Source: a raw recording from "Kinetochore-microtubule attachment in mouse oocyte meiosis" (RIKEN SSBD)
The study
The authors image live mouse oocytes to ask how the stability of kinetochore-microtubule attachments is regulated during meiosis I, including the roles of Aurora B/C kinase and the phosphatase PP2A-B56.

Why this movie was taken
It is one of a set of oocytes expressing mNeonGreen-Nsl1, PP2A-B56ε-mNeonGreen or PP2A-B56ε-mNeonGreen-Nsl1. Nsl1 is a kinetochore protein, so joining B56ε to it is presumably meant to place the phosphatase at kinetochores. The file name lists the two Nsl1 fusions, but which construct this oocyte had is not recorded. Left: fluorescence, green the fusion and magenta H2B-mCherry (chromosomes), a confocal maximum projection of 17 planes 1.5 µm apart, so depth is lost. Right: transmitted light, middle plane only. Field 30 µm, 0.068 µm per pixel in the record. 60 frames about 15.1 min apart, 0 to 891.4 min; 4 are missing and black. The meiotic stage at the start is not recorded. Whole-field jumps are probably microscope re-centring. Images are smoothed, gamma 0.8, with fixed contrast per channel; bleaching is uncorrected. The recording was not chosen for what it shows.

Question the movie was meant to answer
In an oocyte expressing one of these fusions, where is the green signal relative to the chromosomes, and how do the signal and the chromosomes' arrangement change, if at all, over time?

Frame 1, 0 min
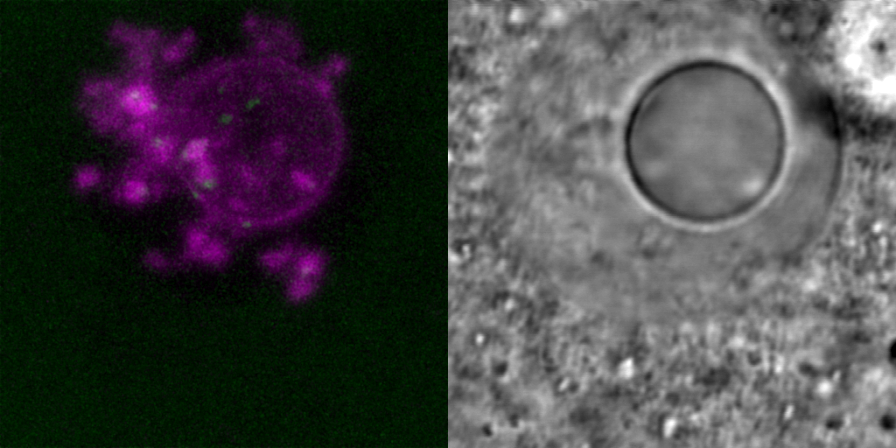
This is a mouse oocyte at prophase I arrest or just leaving it, with its nucleus, the germinal vesicle, apparently still intact. Transmitted light shows a smooth nuclear area of roughly 24 µm, with part of its boundary visible, set in granular cytoplasm and holding a nucleolus about 10 µm wide. H2B-mCherry marks chromatin already gathered into separate clumps, presumably condensing bivalents (paired homologues), around and over the nucleolus, which also carries a diffuse haze and brighter rim.

The fusion's faint haze is weaker in the nuclear region than in the cytoplasm, fitting a barrier that still holds. Small foci lie on several clumps and some over the nucleolus. They are probably centromeres, which often sit near the nucleolus in mouse oocytes, though projection can superimpose different depths.

In mouse oocytes generally, envelope breakdown is followed by spindle assembly over several hours. Kinetochores capture microtubules, Aurora B/C destabilises attachments by phosphorylation, and PP2A-B56 opposes it. Bivalents then align, and homologues separate at anaphase I before a polar body forms. Extra phosphatase at kinetochores might stabilise attachments too early, right or wrong. Without knowing the construct, this oocyte can show localisation and chromosome behaviour, but cannot assign an effect to tethering.

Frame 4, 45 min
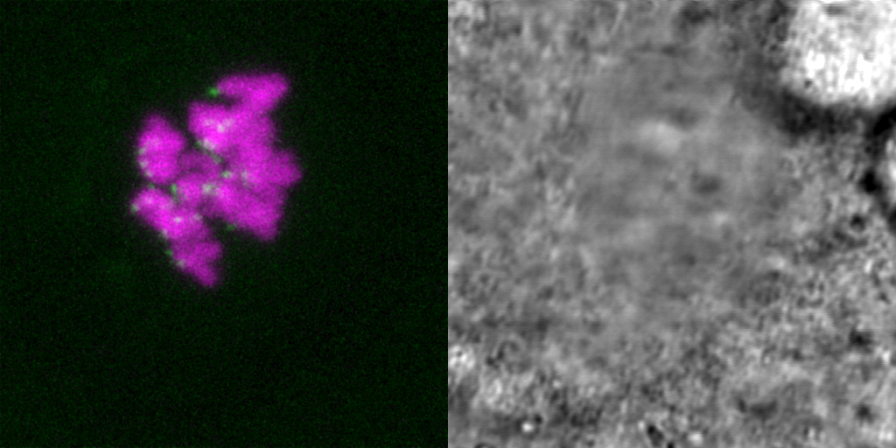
The oocyte has resumed meiosis: its germinal vesicle breaks down and its nucleolus dissolves, probably driven by rising CDK1 activity. By 15 min the nucleolus has shrunk to about 8 µm with a ragged edge, and the fusion's haze is now stronger around the chromosomes than in the cytoplasm, reversing the exclusion at 0 min. The envelope had therefore probably become permeable, though part of the nuclear outline persists. By 30 min that outline and most of the nucleolus are gone, and the haze has faded.

The chromosomes meanwhile collapse from a scatter about 20 µm across into a bright, compact cluster of roughly 10 µm, as chromatin condenses and loses its nuclear scaffold. By 45 min they have loosened into more distinct bodies, probably pushed by early microtubules, which are unlabelled here. The fusion's foci now stand out at chromosome edges and tips, as expected for kinetochores on telocentric mouse chromosomes. No metaphase plate has formed.

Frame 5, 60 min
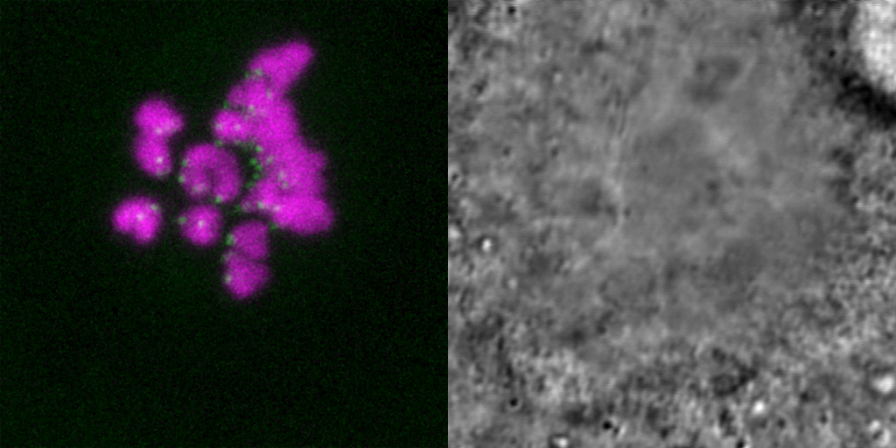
The oocyte is in early prometaphase I, and its chromosomes are individualising: the cluster opens from about 11 by 14 µm to 15 by 17 µm within 15 min. About five bodies, probably single bivalents, now stand apart, while the rest stay packed in a curved mass beside a central gap. One free body is a ring about 4 µm across, the shape expected when crossovers hold homologues together near both ends, although overlap in projection could mimic it.

The fusion stays in small foci at chromosome edges with little elsewhere, as kinetochore localisation predicts. Many foci line the inner edge of the curved mass, facing the gap, though those on the separate bodies point in various directions. In other mouse oocytes, a growing microtubule ball pushes bivalents outward onto its surface before they biorient. That probably drives this spreading, but microtubules are unlabelled, and the foci cannot show whether attachments are stable. No bipolar axis is evident yet.

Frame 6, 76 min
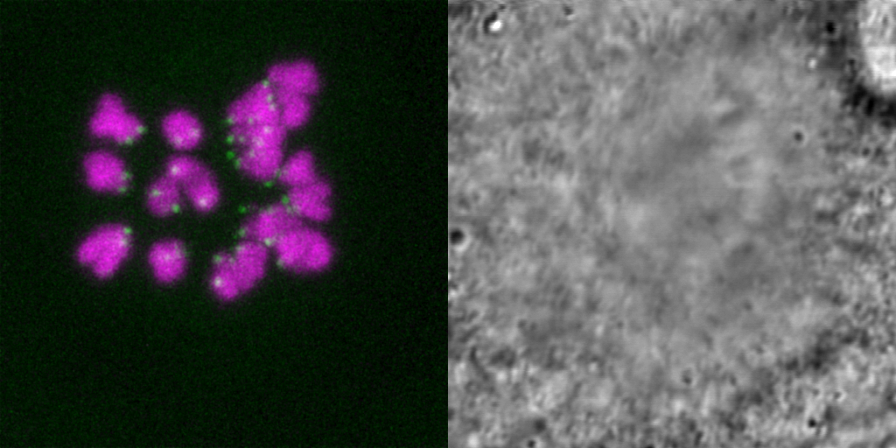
The bivalents continue to be pushed apart and are now spread around a largely open centre. The packed, curved mass has split into at least two clusters with gaps between them, and the separate bodies on the other side have moved outward, widening the set from about 15 to 17 µm across.

The kinetochore foci have also become more consistently oriented. Peripheral bodies carry one or two on the side facing the centre, with arms pointing outward, and foci line the inner edges of the clusters, some slightly clear of the chromatin. An arch-shaped body with several foci remains near the middle, perhaps above or below the others in depth.

Mouse oocytes are known to form such an arrangement, a prometaphase belt, when microtubules engage kinetochores and push arms outward. That is the likely cause here, with microtubules unseen. Foci paired on one side give no clear sign of biorientation, and attachment stability remains unknown.

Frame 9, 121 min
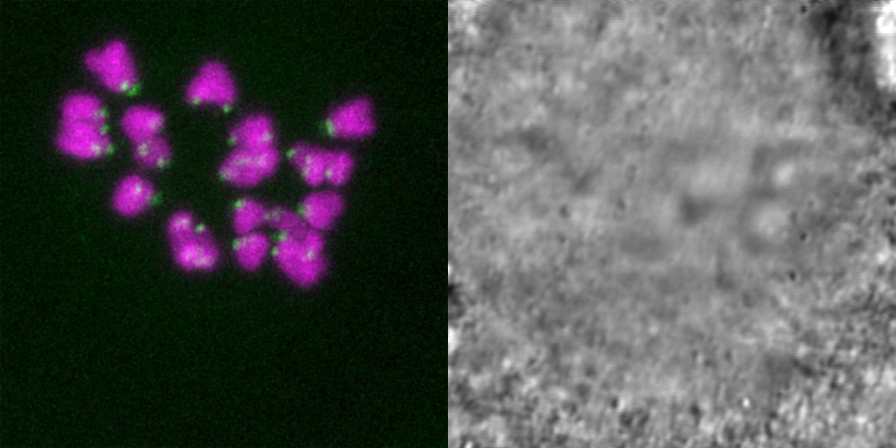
The oocyte remains in prometaphase I and keeps individualising its bivalents as they spread further apart. The two packed clusters have broken up, leaving about 15 or more separable bodies of the 20 bivalents expected in mouse. Most of the widening, from about 17 to 20 µm, happened by 91 min; the set is now about 21 by 17 µm, still with no metaphase plate.

Most peripheral bivalents keep their kinetochore foci, marked by the fusion, toward the interior and their arms outward. One triangular bivalent shows two foci about 2 µm apart at its inward-facing corners. If these are its homologous kinetochores, they are not yet clearly pulled to opposite sides. Several bodies still lie inside the ring, so it may be a shell or tilted belt flattened by projection.

A growing microtubule array probably keeps pushing arms outward while kinetochores stay engaged along its sides, where lateral contacts are common at this stage in other mouse oocytes. The foci persist, but neither attachment type nor stability can be read from them.

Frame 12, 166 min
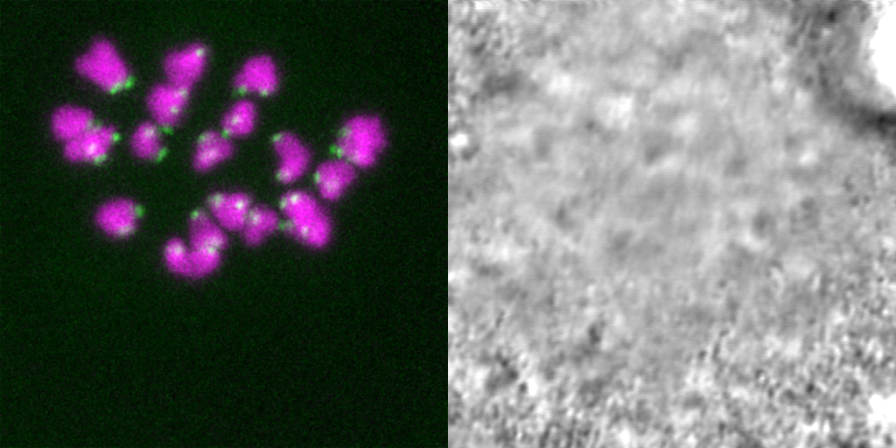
The oocyte is still in prometaphase I, and its bivalents now rearrange more than they spread. The set stays about 22 by 16 µm, so the earlier outward push has nearly levelled off, while individual bivalents shift, turn and separate. On one side, several join into an irregular chain at 136 min, then stand mostly apart by 166 min.

Many kinetochores, marked by the fusion's foci, still face the interior. A curved bivalent now carries foci near both ends, about 2.5 µm apart, with its chromatin bowed outward. This could be early stretching between homologous kinetochores, but both foci lie on its inward side. Near the periphery, an elongated body shows a focus toward its outer end from 151 min, so orientation is not uniform.

Microtubules are probably pulling and sliding kinetochores in different directions before a shared axis forms. About 2.5 h after envelope breakdown, no plate is not unusual for mouse oocytes. Persistent foci show continued kinetochore localisation, not attachment stability.

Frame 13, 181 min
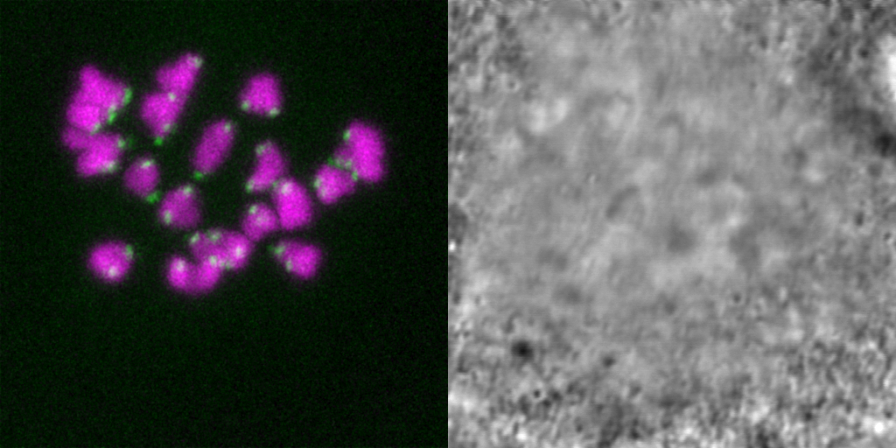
The oocyte remains in prometaphase I, but at least one bivalent now looks stretched between its two kinetochores. Near the middle of the set, an elongated body carries a focus of the fusion at each end, about 3.7 µm apart, with the lower focus just beyond the chromatin. It probably derives from one of the two compact bodies there at 166 min, although 15 min between frames makes that match uncertain. Opposed pulling on homologous kinetochores would produce this shape, making it the best biorientation candidate so far; rotation into side view could also reveal it.

A longer form nearby, lying roughly parallel, has foci at its two far ends nearly 6 µm apart and more foci midway. It is probably two overlapping bivalents, each with foci about 3 µm apart, so others may be starting to stretch too. Elsewhere the triangular and curved bivalents still hold both foci on one side, about 2 and 2.6 µm apart, while several bodies crowd together at one edge. The set stays about 22 by 16 µm without a plate. Microtubules are probably engaging bivalents individually before a common axis forms, and a stretched shape cannot establish stable attachment.

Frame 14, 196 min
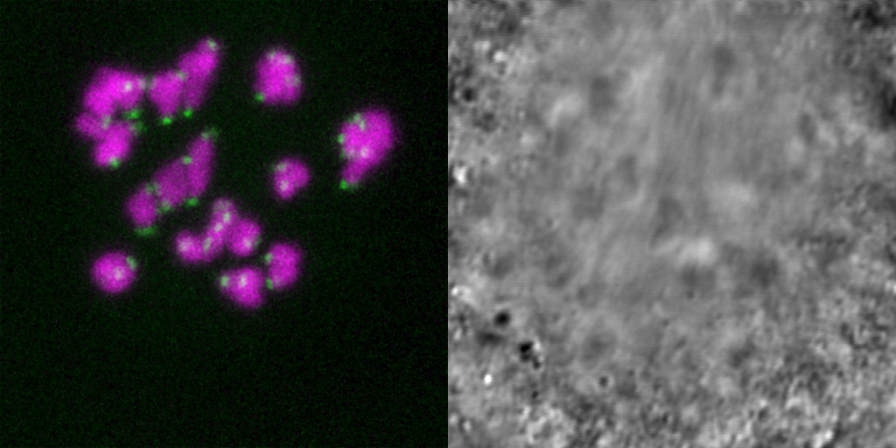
Several bivalents are now stretching along a similar direction, the first sign of a shared spindle axis. Three in the middle of the set stand side by side, with the fusion's foci at opposite ends about 4.7, 3.4 and 3.0 µm apart. They are probably the 3.7 µm candidate and its two neighbours, whose foci were about 2.2 µm apart at 181 min. Two bivalents above them have elongated roughly parallel, with foci about 4.7 and 3 µm apart. This weakens chance rotation as the explanation and favours opposed pulling on homologous kinetochores, although both could contribute. Faint parallel streaks in transmitted light may be spindle fibres.

The oocyte is still in prometaphase I: the stretched groups lie at different levels along this axis, and some peripheral bivalents keep both foci on one side. Bipolar forces are probably emerging before congression is complete; lasting attachment stability remains untested.

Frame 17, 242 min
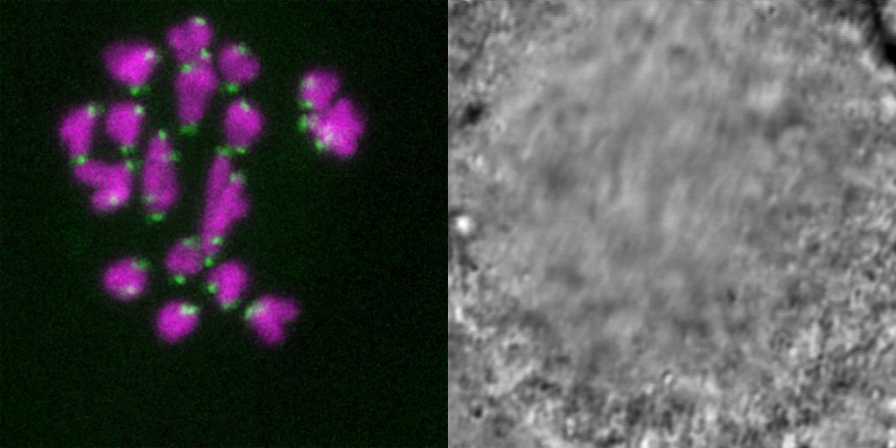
The oocyte now pulls many of its bivalents along one shared axis, so a bipolar spindle is probably established, but it still has no metaphase plate. In the middle of the set, the longest bivalent has probably stretched from about 4.7 µm between opposite foci of the fusion to 6 µm at 212 min and 7 µm at 227 and 242 min. Some overlap with a neighbour makes these values approximate. Other bivalents have foci at opposite ends, 4 to 5.5 µm apart, or stay compact at 2.5 to 3 µm. Most stretched ones lie roughly parallel, supporting biorientation under opposed pulling.

Their levels differ, however, and the set now spans about 22 µm along the axis instead of 18 µm, probably because spindle elongation carries bivalents apart. Those at the lower end and one side still direct many kinetochores inward. Stretching is thus outpacing congression; premature attachment stabilisation could contribute, but no comparison here tests that.

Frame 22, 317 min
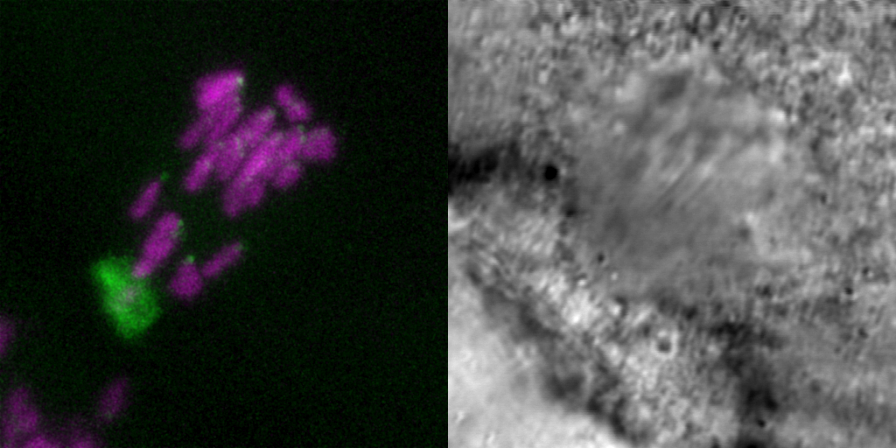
The oocyte has entered anaphase I without visibly gathering its chromosomes into a tight metaphase plate. By 287 min more bivalents had joined a parallel, stretched array, but outlying ones still held kinetochores on their inward side. By 302 min there are two separated sets, most chromosomes leading poleward with the fusion's foci and trailing their arms, as expected when homologues part. At 317 min the sets are farther apart, one partly outside the field; a few chromosomes lag behind the other, most with foci toward their own set.

Onset, about 4.5–5 h after envelope breakdown, looks early: in other mouse oocytes checkpoint protein leaves kinetochores gradually between 3 and 7 h, until anaphase (PMC5665484). Prematurely stabilised attachments could have satisfied the checkpoint, or a phosphatase could have silenced it more directly; neither is tested here.

Foci have faded, while a bright patch about 5 by 3 µm appears between the sets, near a possible cleavage furrow. Two other oocytes of this set also gather fusion between separating chromosomes, so a midzone structure is likelier than debris. It does not identify the fusion. B56 may pass to KIF4A at the central spindle in mitosis (PMC12357305), but mouse-oocyte kinetochores also bind Prc1, which accumulates in the midzone at anaphase I (PMC7253481), so a kinetochore protein might follow. Accurate segregation cannot be confirmed.

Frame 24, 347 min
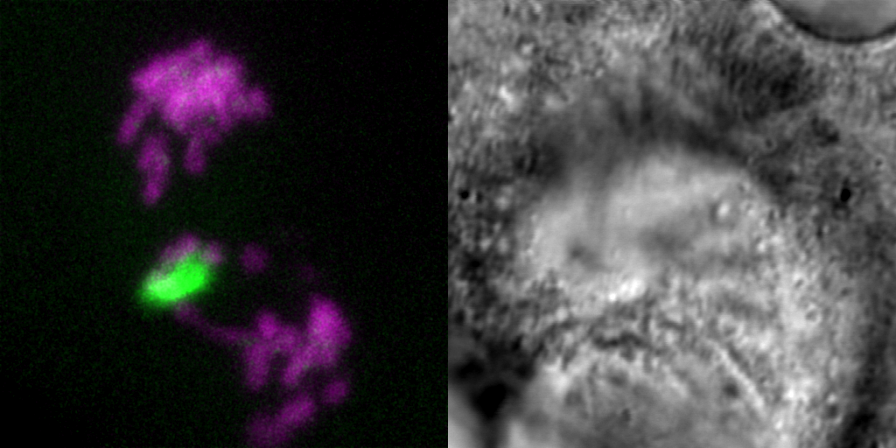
The oocyte moves from anaphase I into what is probably telophase I, but it does not clear all its chromatin from the midzone. In one set, most laggards still trailed in a file at 332 min. By 347 min they have largely been drawn up, leaving short arms below a compact mass with softened outlines, as poleward pulling and clustering would produce. At least one body still lies between the sets, more chromatin touches the bright patch, and a thin H2B-mCherry thread runs from there to the other set. This suggests lagging chromosomes or a chromatin bridge, though projection could overlay depths.

The fusion's patch has persisted and brightened while keeping nearly the same size, about 5 by 3 µm, and lies roughly across the division axis. Its persistence there makes chance debris less likely and suggests that more fusion is collecting on one midzone structure, though depth could affect brightness; its size gives no clear sign that a furrow is compacting it. Curved boundaries and a notch in transmitted light hint at ingression, but a completed polar body is not evident. Kinetochore foci are barely detectable, perhaps through release, depth or bleaching.

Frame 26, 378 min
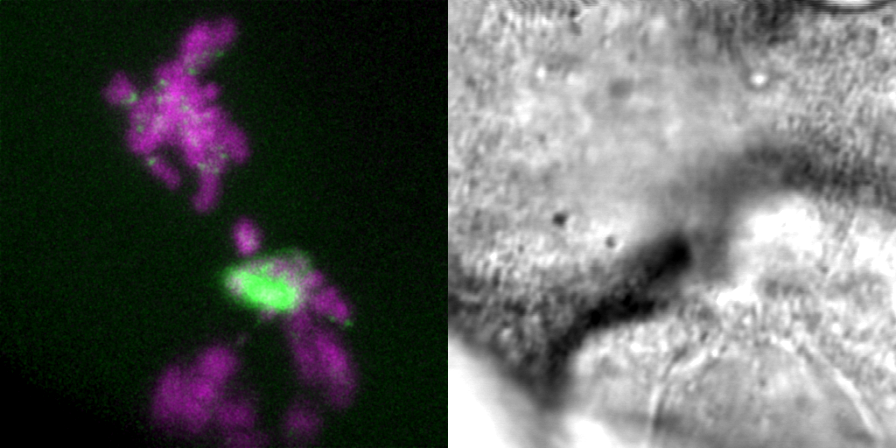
The oocyte is now probably in cytokinesis, with chromatin still in the division plane. A dark cleft, indistinct at 347 min, runs inward from the cell edge by 378 min and ends beside the fusion's patch, as expected if a furrow is closing around a central spindle. The patch persists at about 5 by 3.5 µm, further favouring a midzone structure over debris, although complete separation is not shown.

Two elongated chromosomes trail beside the upper set at 363 min; by 378 min one compact body remains between it and the patch, so at least some were probably drawn in. Chromatin still overlaps the patch and reaches toward the other set, which is now split into two groups. Segregation therefore looks disorderly, and the furrow could trap chromatin.

The upper set has loosened, and small foci reappear across it. Kinetochores are probably regaining the fusion as the oocyte heads toward meiosis II, which makes bleaching alone an unlikely explanation for their earlier fading, although changed depth or orientation could contribute.

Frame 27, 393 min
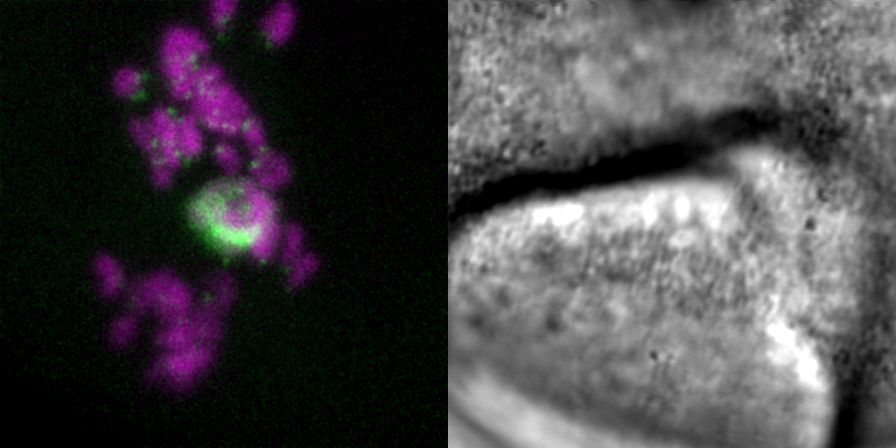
The oocyte is deepening the division into two compartments, but its chromatin still spans the boundary. The cleft is now a long continuous line, and below it a rounded lobe about 25 µm wide is taking shape, probably the first polar body, rather large if so. The lower chromosome set lies within this lobe. The cleft cannot be followed cleanly past its inner end, so complete separation is not shown.

The fusion's dense patch has opened into a rounder, partly hollow shell about 6 by 5 µm, brightest along one edge, with chromatin overlapping its interior. A midzone turned more end-on would look like this, as would fusion gathering around trapped chromatin; one projection cannot separate them.

The upper set has spread into distinct chromosomes with clearer kinetochore foci, and its nearest members almost reach the patch. Telophase clustering is probably giving way as a meiosis II spindle starts to form. The lower set shows few foci, perhaps because of depth.

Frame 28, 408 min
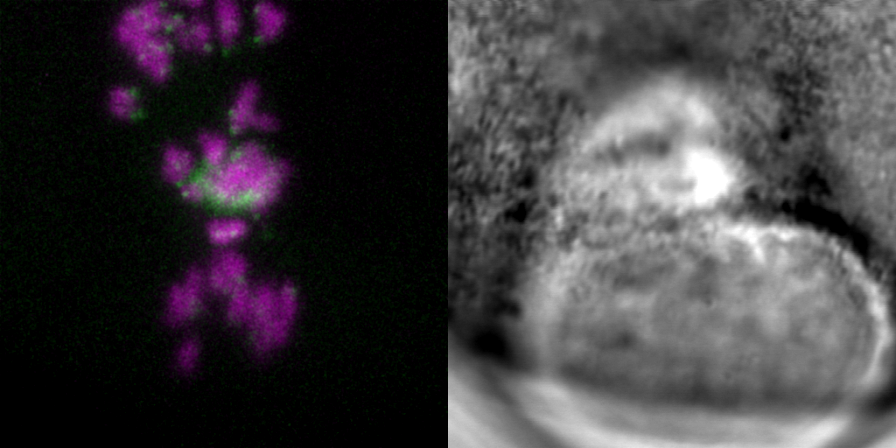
The oocyte is probably dismantling its midzone while chromatin stays at the division site. The fusion's shell has dimmed sharply, keeping its strongest signal along the lower edge, while H2B-mCherry chromatin now fills much of an area about 7 by 5 µm. Such fading fits central-spindle disassembly, though a changed view of the structure could contribute. A separate body about 2.5 µm long lies near the upper margin of the lobe, between this chromatin and the lower set.

The lobe now has a rounder outline, about 24 by 13 µm, and holds the lower chromosomes, which strengthens its reading as a large polar body. The long cleft is no longer visible; a dome adjoins the lobe where the trapped chromatin lies. Rotation or a focus change could explain this, as could partial furrow regression, so abscission remains unproven.

The upper set has drawn away from the midzone, leaving several bodies behind, and its foci persist. Meiosis II spindle forces may be moving these chromosomes, but no plate is visible.

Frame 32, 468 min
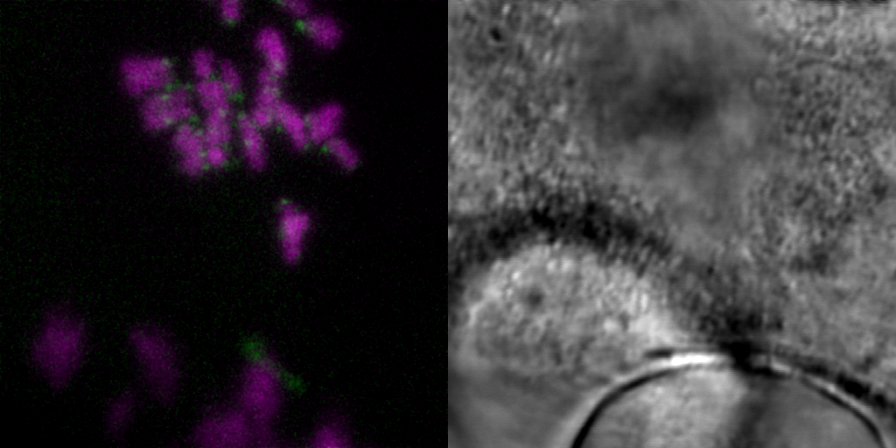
The oocyte is clearing its division site and regathering chromosomes, probably on a forming meiosis II spindle. At 423 min chromatin still fills the midzone, with the fusion concentrated on one side of it. By 438 min several bodies form a file leading from there to the oocyte's set. By 468 min that set is an irregular group about 16 by 10 µm. One body trails between it and the lobes, with a few others beyond the group. Most of the trapped chromatin probably entered the oocyte, though some may have joined the lower set.

The fusion's shell has shrunk to a thin streak about 5 µm long at the upper edge of a sharply outlined dome. This fits a midzone remnant and weakens furrow regression, but abscission is still unproven. A granular lobe lies beside the dome, so the extruded material may be divided or irregular. Its chromatin is dim and blurred, perhaps from depth or deterioration.

Foci persist on the oocyte's chromosomes, which overlie a smoother, possibly spindle-occupied zone, but no plate has formed.

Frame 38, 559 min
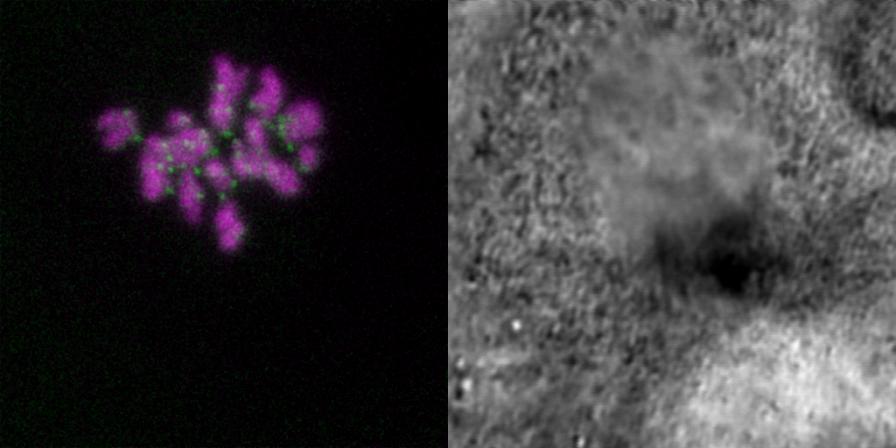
The oocyte is finishing its regathering of stray chromosomes and keeping them in one group, probably on a meiosis II spindle that has not aligned them. Outlying bodies beyond the group had mostly joined by 499 min. The last straggler closes in more slowly: it carries the fusion's focus at its group-facing end and nearly touches the group by 559 min. That kinetochore-first orientation fits microtubule pulling.

The set, about 15 by 13 µm, is still reshuffling. At 559 min many arms radiate outward with foci toward the interior, some foci in closely spaced pairs, as expected for sister kinetochores. This resembles a prometaphase arrangement; a disordered plate seen end-on is possible. The smoother zone beneath the chromosomes probably remains spindle-occupied. About 4 h after anaphase I, alignment seems slow, though its cause is untested.

The midzone remnant was still visible at 529 min but has left the field with the lobes, so abscission remains unresolved.

